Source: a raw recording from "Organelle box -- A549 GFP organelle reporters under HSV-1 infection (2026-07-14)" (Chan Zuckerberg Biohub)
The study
Live A549 human lung adenocarcinoma cells, each well carrying one GFP-tagged organelle marker, are left uninfected or given mCherry-tagged herpes simplex virus 1 (HSV-1) at MOI 3, then imaged on a spinning-disk confocal every 3 hours.

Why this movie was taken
It is one of 32 infected fields (wells C5, D5) filmed with this marker, beside 18 uninfected fields (A5, B5). The collection records organelle reporters with and without infection; this field was not chosen for what it shows. Four panels of one field: top left, GFP-tagged PNPLA2, a marker for lipid droplets (maximum projection, which may not span the cells' whole depth); top right, label-free phase, one plane; bottom left, the virus's mCherry, which fills infected cells, one plane; bottom right, Hoechst (DNA), one plane. Six frames at 0, 3, 6, 9, 12 and 15 h after virus was added; 0.351 µm per pixel. Cells can move, divide or detach unseen between frames. Fluorescence is shown at fixed contrast with gamma 0.7, and the brightest parts can saturate. Bleaching, drift and focus are not corrected.

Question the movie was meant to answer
Over 15 h after virus is added, do the PNPLA2 signal, the mCherry signal, the nuclei and the cells' shape change, and if so, when and in which cells?

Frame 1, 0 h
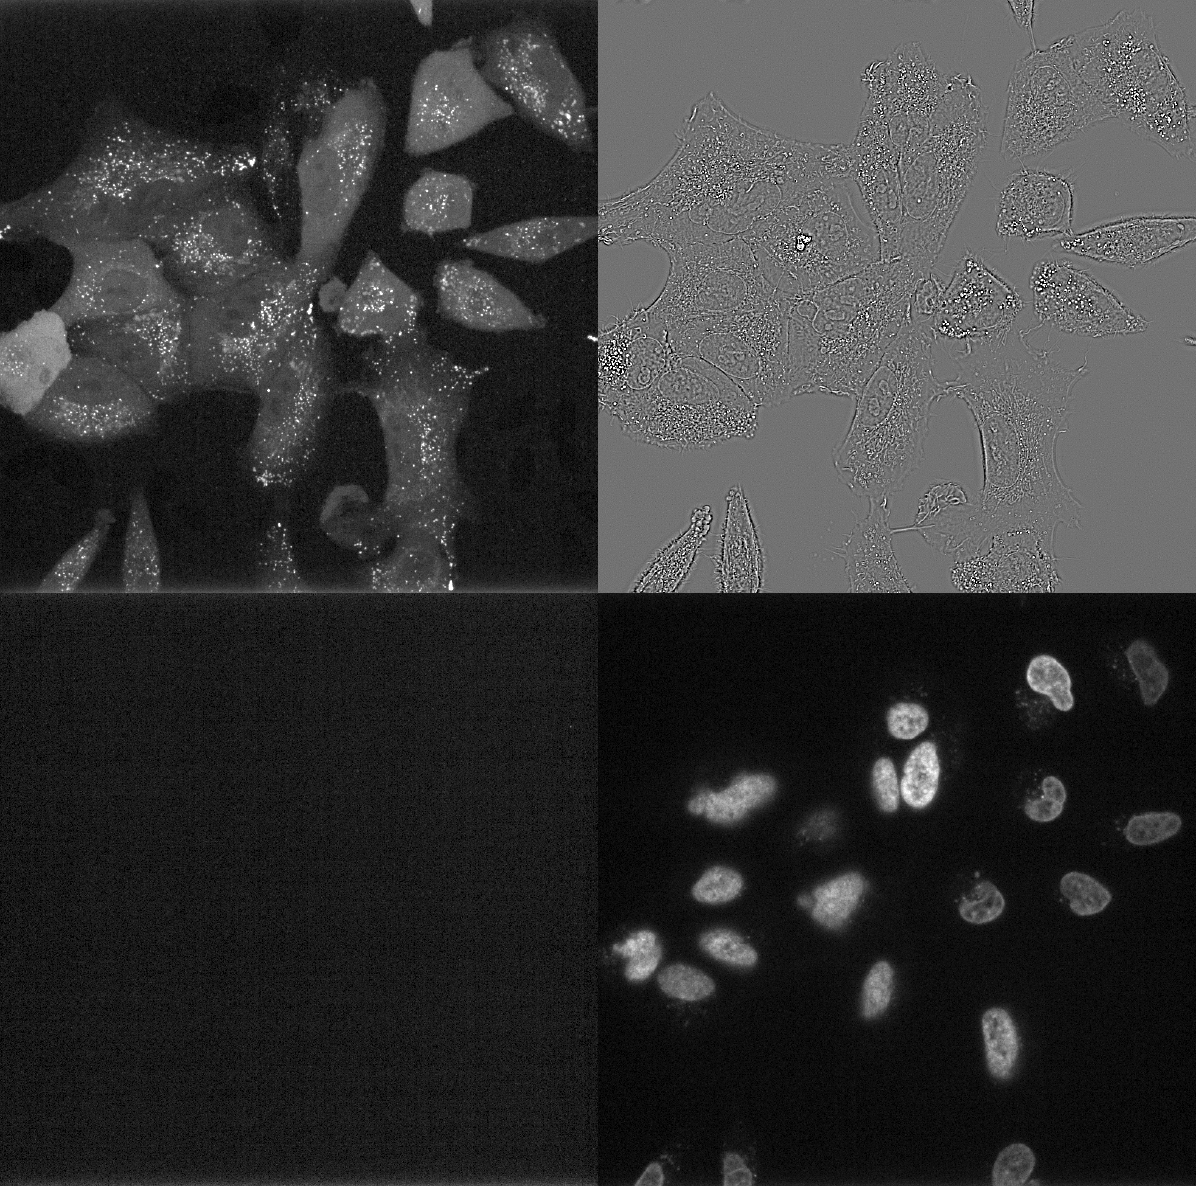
These A549 lung cells store neutral fat in lipid droplets, and PNPLA2 (ATGL) is the lipase that begins releasing it by clipping a fatty acid from triglyceride at the droplet surface. From other work, PNPLA2 moves between cytosol and droplets as lipid demand changes. HSV-1 delivers its genome through nuclear pores, expresses genes and replicates DNA in the nucleus, and needs membrane for new virions. The experiment asks whether infection, reported by virus-encoded mCherry, alters this lipase pool, the nuclei and cell shape.

At 0 h the cells look uninfected by every readout. None shows mCherry above background, as expected before viral genes have been expressed, so this cannot tell which cells have already taken up virus. PNPLA2 marks many small puncta, probably droplets, often gathered beside the nucleus or toward one end of the cell, over a diffuse, probably cytosolic pool. That pool varies between cells and is strongest in one cell at the edge of the cluster. Most cells are flat and attached, some spread in contact with neighbours, others isolated and spindle-shaped or angular. The nuclei are in interphase with textured chromatin; several are already lobed or notched, so irregular outlines later will not by themselves indicate infection.

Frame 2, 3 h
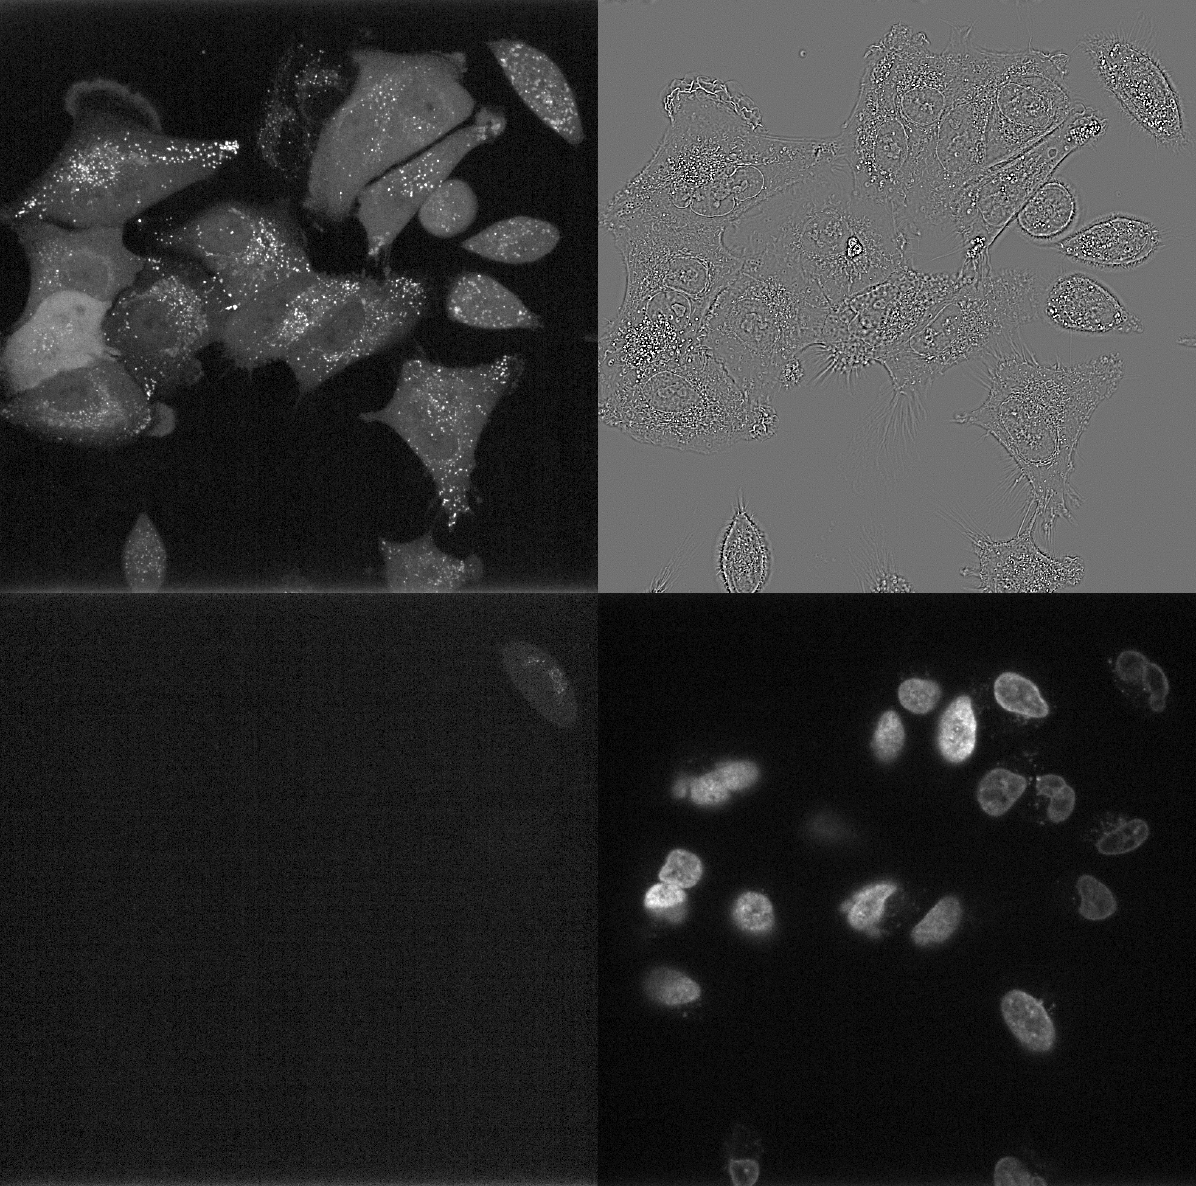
Viral gene expression has become detectable, clearly in one cell and barely in a second. The isolated cell at the upper edge now carries faint mCherry throughout, with brighter flecks over or beside its nucleus; the neighbouring spindle cell is only just above background. The first is probably the angular cell that touched a neighbour at 0 h. It is now separate and spindle-shaped, with PNPLA2 puncta finer and more scattered. Its DNA, dim but fairly even at 0 h, is now weighted to the nuclear rim, and the spindle cell's DNA has shifted the same way, perhaps as early replication displaces chromatin. A lower-edge nucleus without detectable mCherry looks similar, so focus or cell shape may contribute.

The other cells lack detectable mCherry, which does not make them uninfected, since reporter protein must accumulate and mature. Yet the cells already cover about 18% less area, while cells in uninfected fields spread over the same interval. Retraction fibres trail some edges although one cell still ruffles, so contraction probably begins before the reporter appears. One small cell, probably the polygonal one seen earlier, has rounded and its PNPLA2 is now mostly diffuse: either lipase left its droplets or rounding blurred them.

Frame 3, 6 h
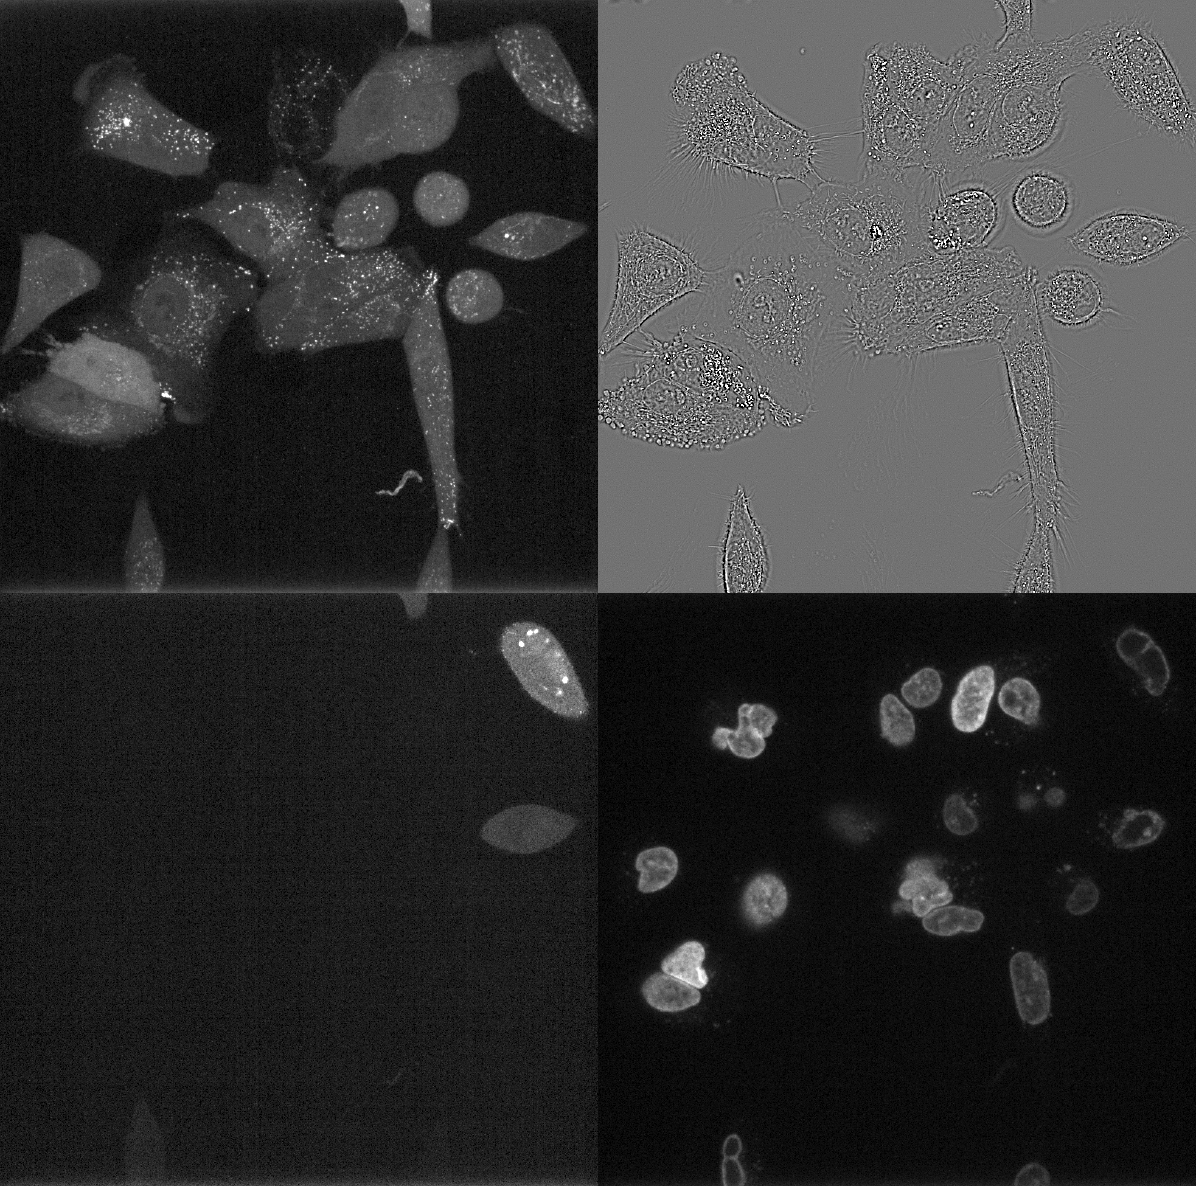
Viral gene expression is strengthening and now detectable in more cells. The first mCherry-positive cell has brightened throughout, and its fine flecks have given way to a few large foci near the nuclear ends, possibly reporter aggregates or vesicles. The neighbouring spindle cell is clearly positive, two cells at the lower edge faintly so, and a positive cell now reaches the upper edge. This stagger probably reflects differences in viral dose and in the onset of expression.

The three positive cells with well-resolved nuclei have hollow, rim-weighted DNA, consistent with replication compartments pushing chromatin outward, which in Vero cells begins around 4 h [PMC6832731]. One lower-edge nucleus was rim-weighted at 3 h without detectable mCherry, and a newly elongated, long spindle cell is shifting that way while still at background, so chromatin change may precede the reporter in some cells. Uninfected nuclei stay filled, so focus alone is unlikely, though contraction may contribute.

Two more cells have rounded, the elongated cluster cell without detectable mCherry and the probable teardrop-shaped one with barely any. Cells now cover about 30% less area than at 0 h. PNPLA2 puncta persist in the brightest infected cell, joined by curved strands beside its nucleus, which argues against wholesale lipase release there.

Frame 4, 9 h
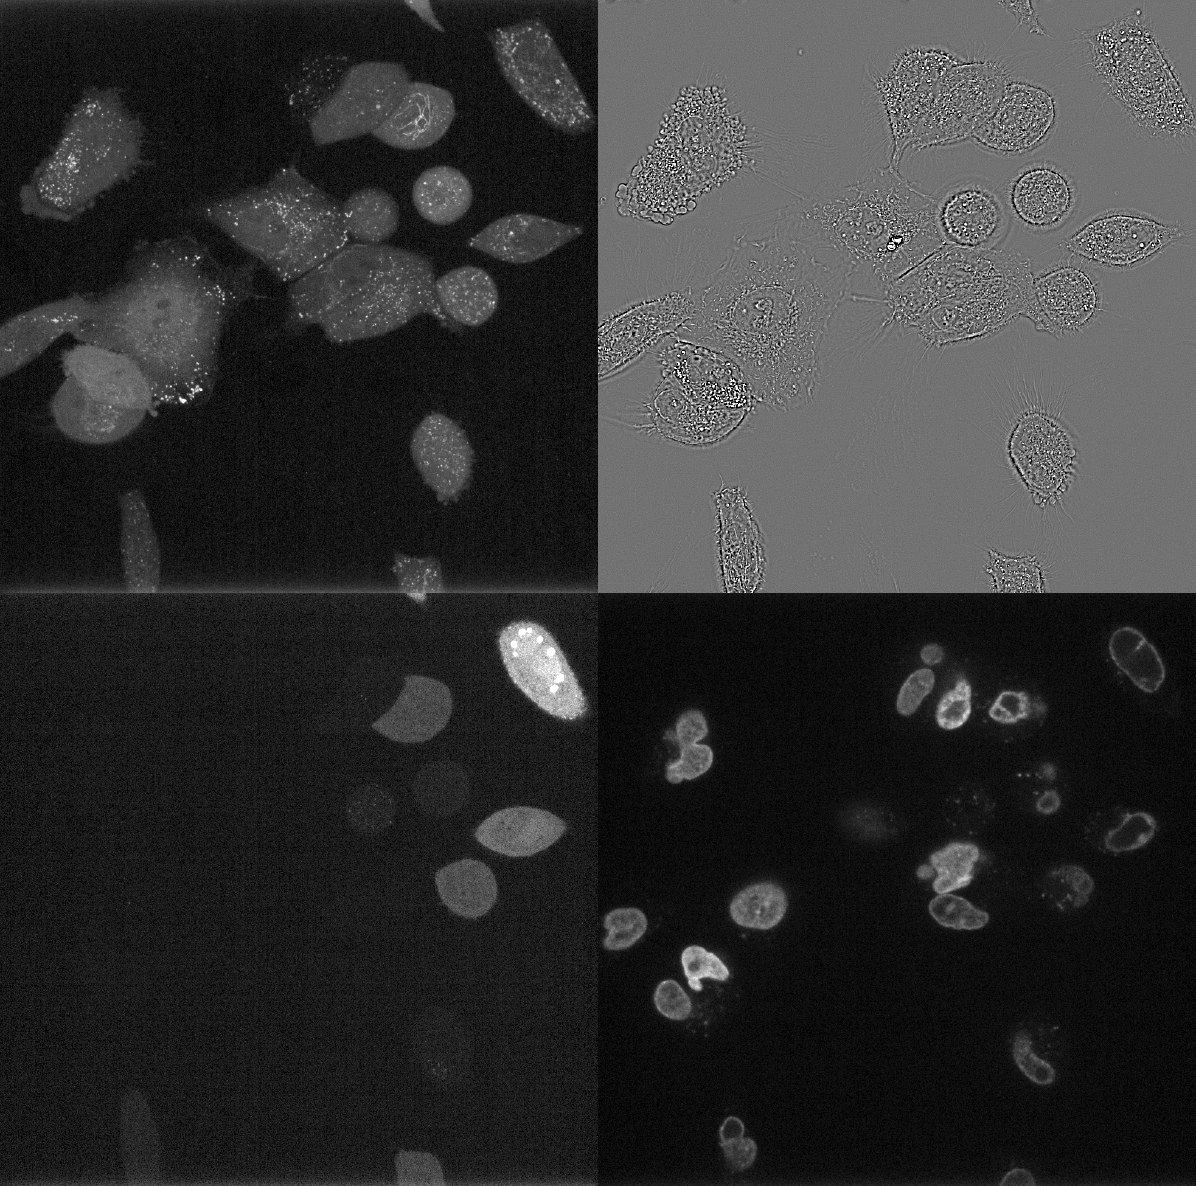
Infection is now visible as viral gene expression in more cells. The three round cells all carry mCherry, one clearly and two faintly, and those two had been round while still at background, so rounding can come before detectable mCherry. The long spindle cell fits this, having retracted to a short oval with barely detectable mCherry and a curved nucleus. Viral disruption of adhesion and cytoskeleton probably contributes, since cells now cover about 40% less area than at 0 h, whereas uninfected cells keep or gain area. The large upper-left cell has also retracted and is covered in blebs, without detectable mCherry.

Two upper-cluster cells have become positive, one clearly and its neighbour just above background. Chromatin is a ring around a dark interior in the first and has dark voids in the second, consistent with replication compartments expanding at about the time the reporter appears. In the brighter cell, previously diffuse PNPLA2 now includes bold curved strands over the nucleus, perhaps on remodelled membrane or as protein assemblies.

The first infected cell has brightened further, with larger mCherry foci, yet keeps PNPLA2 puncta. The round, formerly polygonal cell again shows distinct puncta, so any loss from its droplets did not last. The flat central cells remain puncta-bearing without clear mCherry.

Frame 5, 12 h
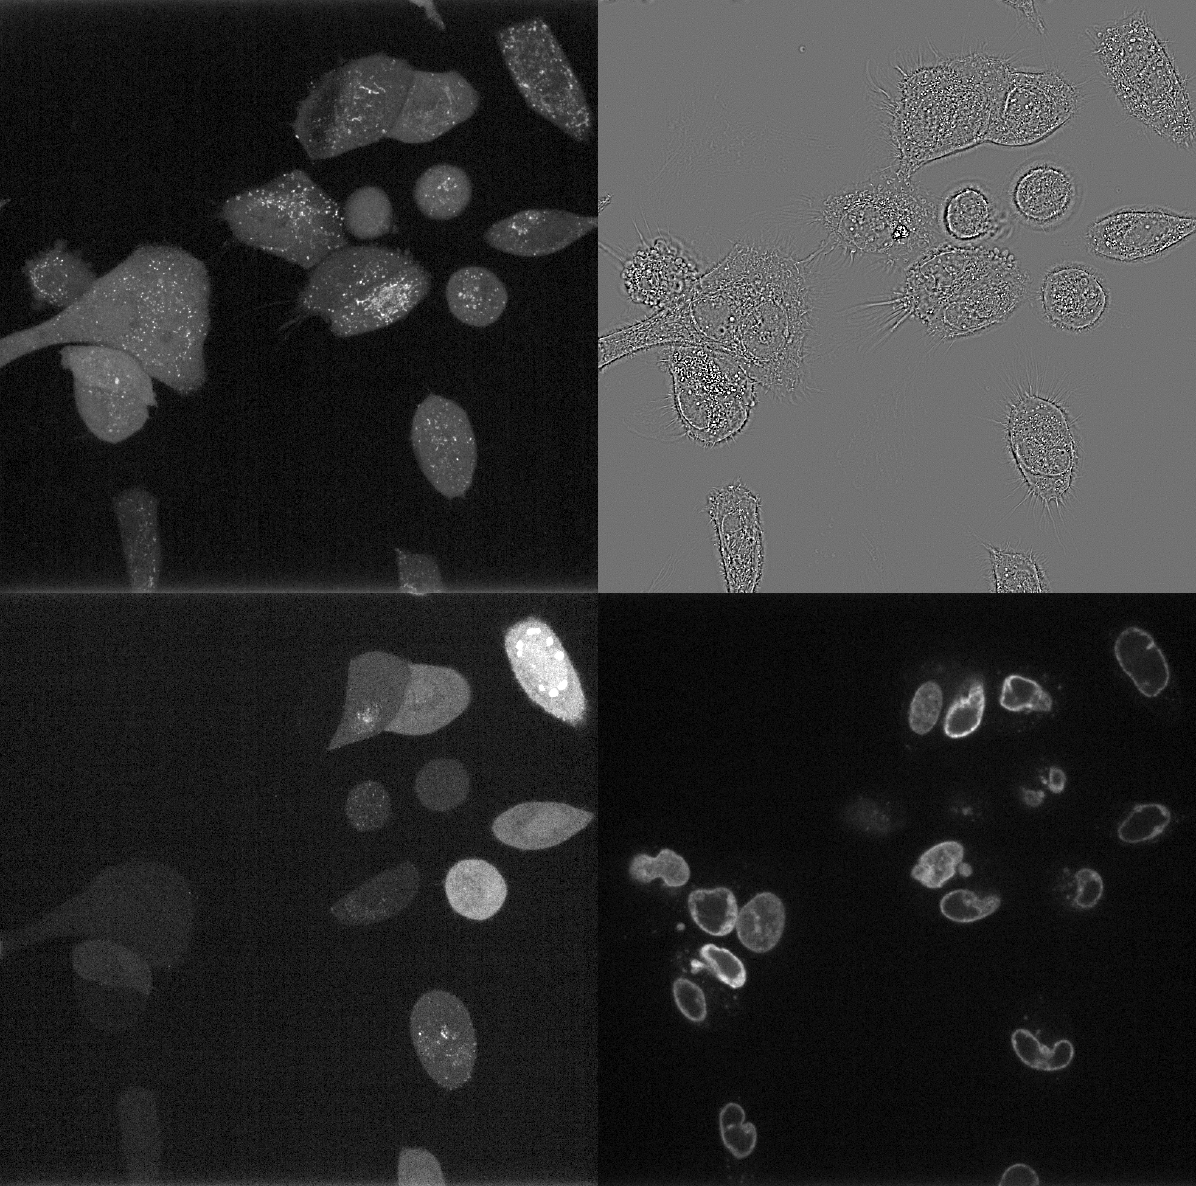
Infection has now reached detectable viral gene expression in most cells. The faint upper-cluster cell has brightened more than tenfold, and the lower central cell and left-hand group are newly, faintly positive. One round cell and the short oval cell have brightened strongly and the two dimmer round cells about threefold, while the earliest positive cells rose little and one lower-edge cell has stayed dim since 6 h, so reporter output differs widely between cells. Several nuclei, including three in the left group, have hollowed to bright rims, consistent with growing replication compartments. Beside the lower central positive cell, whose nucleus is hollowing, an mCherry-negative neighbour keeps textured chromatin.

PNPLA2 reorganisation looks transient: strands have largely gone from the cell that had them at 9 h, while its brightening neighbour and the lower central cell have gained strands or a perinuclear tangle. This probably reflects lipase on remodelled membrane or in assemblies; puncta persist elsewhere.

The flat left cell and its edge neighbour now share one apparent outline and even mCherry around a hollow and a textured nucleus, suggesting fusion, though tight overlap could look alike. The blebbing cell has contracted and moved beside them without clear mCherry, so infection there is unproven.

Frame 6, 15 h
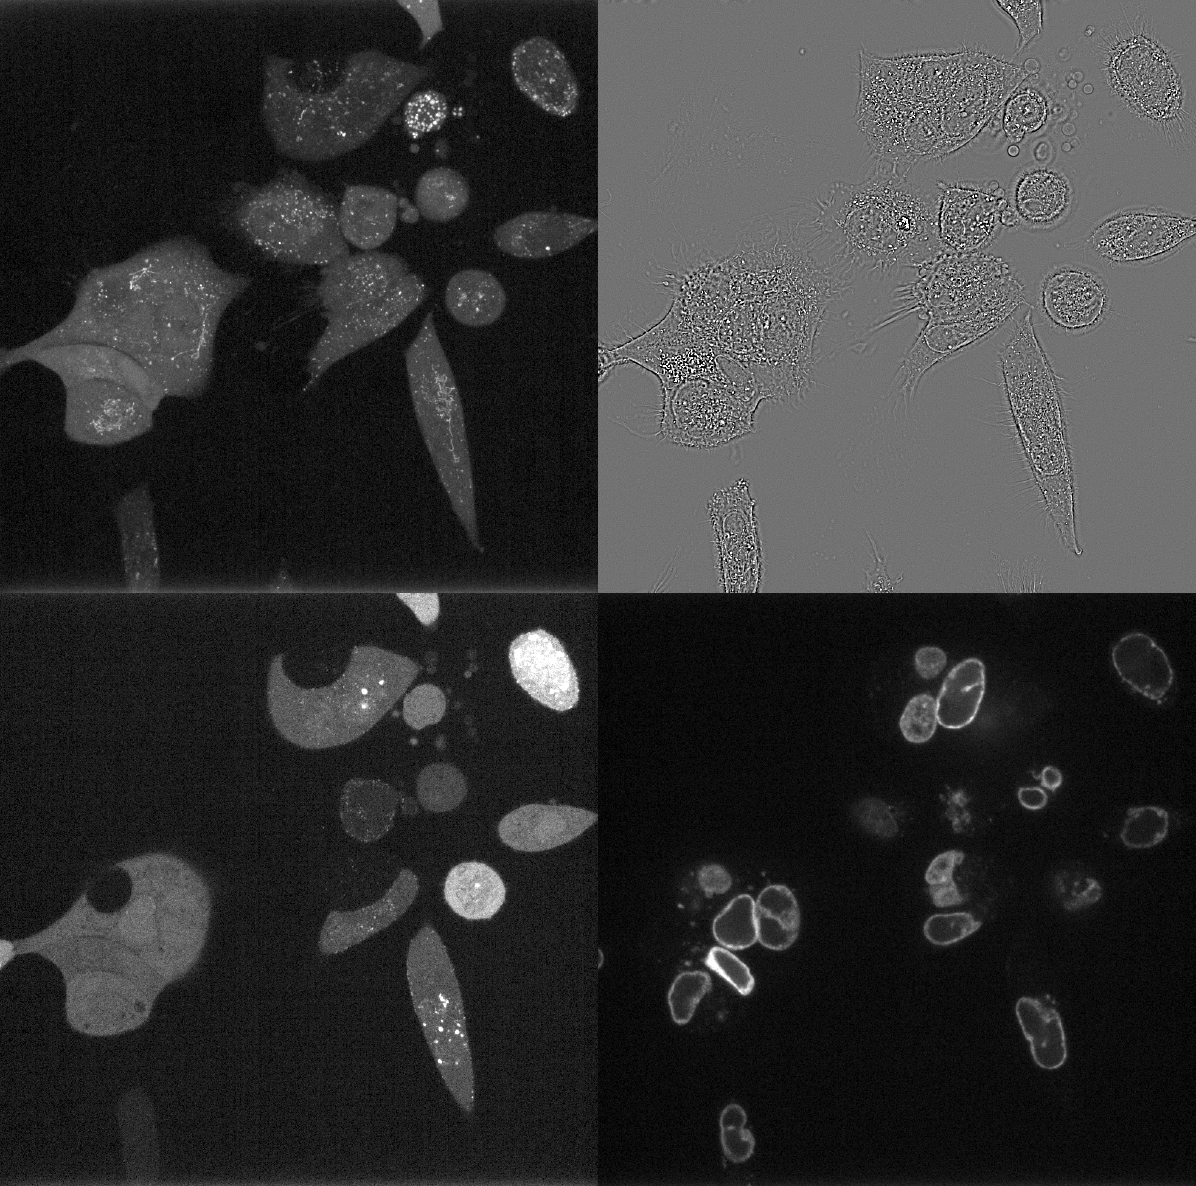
Infection is now deep in most cells, and fusion looks more likely. In the left group mCherry, unequal at 12 h, has risen and nearly evened out, and the textured nucleus inside the shared outline has hollowed, leaving thin chromatin septa, probably around replication compartments. In the upper cluster a cell near background at 12 h has apparently merged: its still-textured nucleus lies beside a hollow one in evenly bright mCherry. The lower central pair instead keeps a sharp border between positive and nearly negative cells. Co-infection with overlap remains possible.

The contracted blebbing cell apparently sits in an mCherry-free pocket in the left group, its nucleus small and compact. A similar pocket in the upper cluster also holds a small nucleus. The brighter upper-cluster cell has probably collapsed into the nearby round, mCherry-positive body, surrounded by blebs and packed with bright PNPLA2 puncta, consistent with dying and concentrated droplets.

PNPLA2 strands again move between cells: the lower central cell has lost its tangle, while the left group and the re-elongated spindle cell have gained strands or clusters. That cell's re-extension shows its retraction was reversible. The first infected cell has contracted by over a third, though its nucleus is about 60% larger in section than at 0 h. The flat central cell remains without clear mCherry, with puncta.

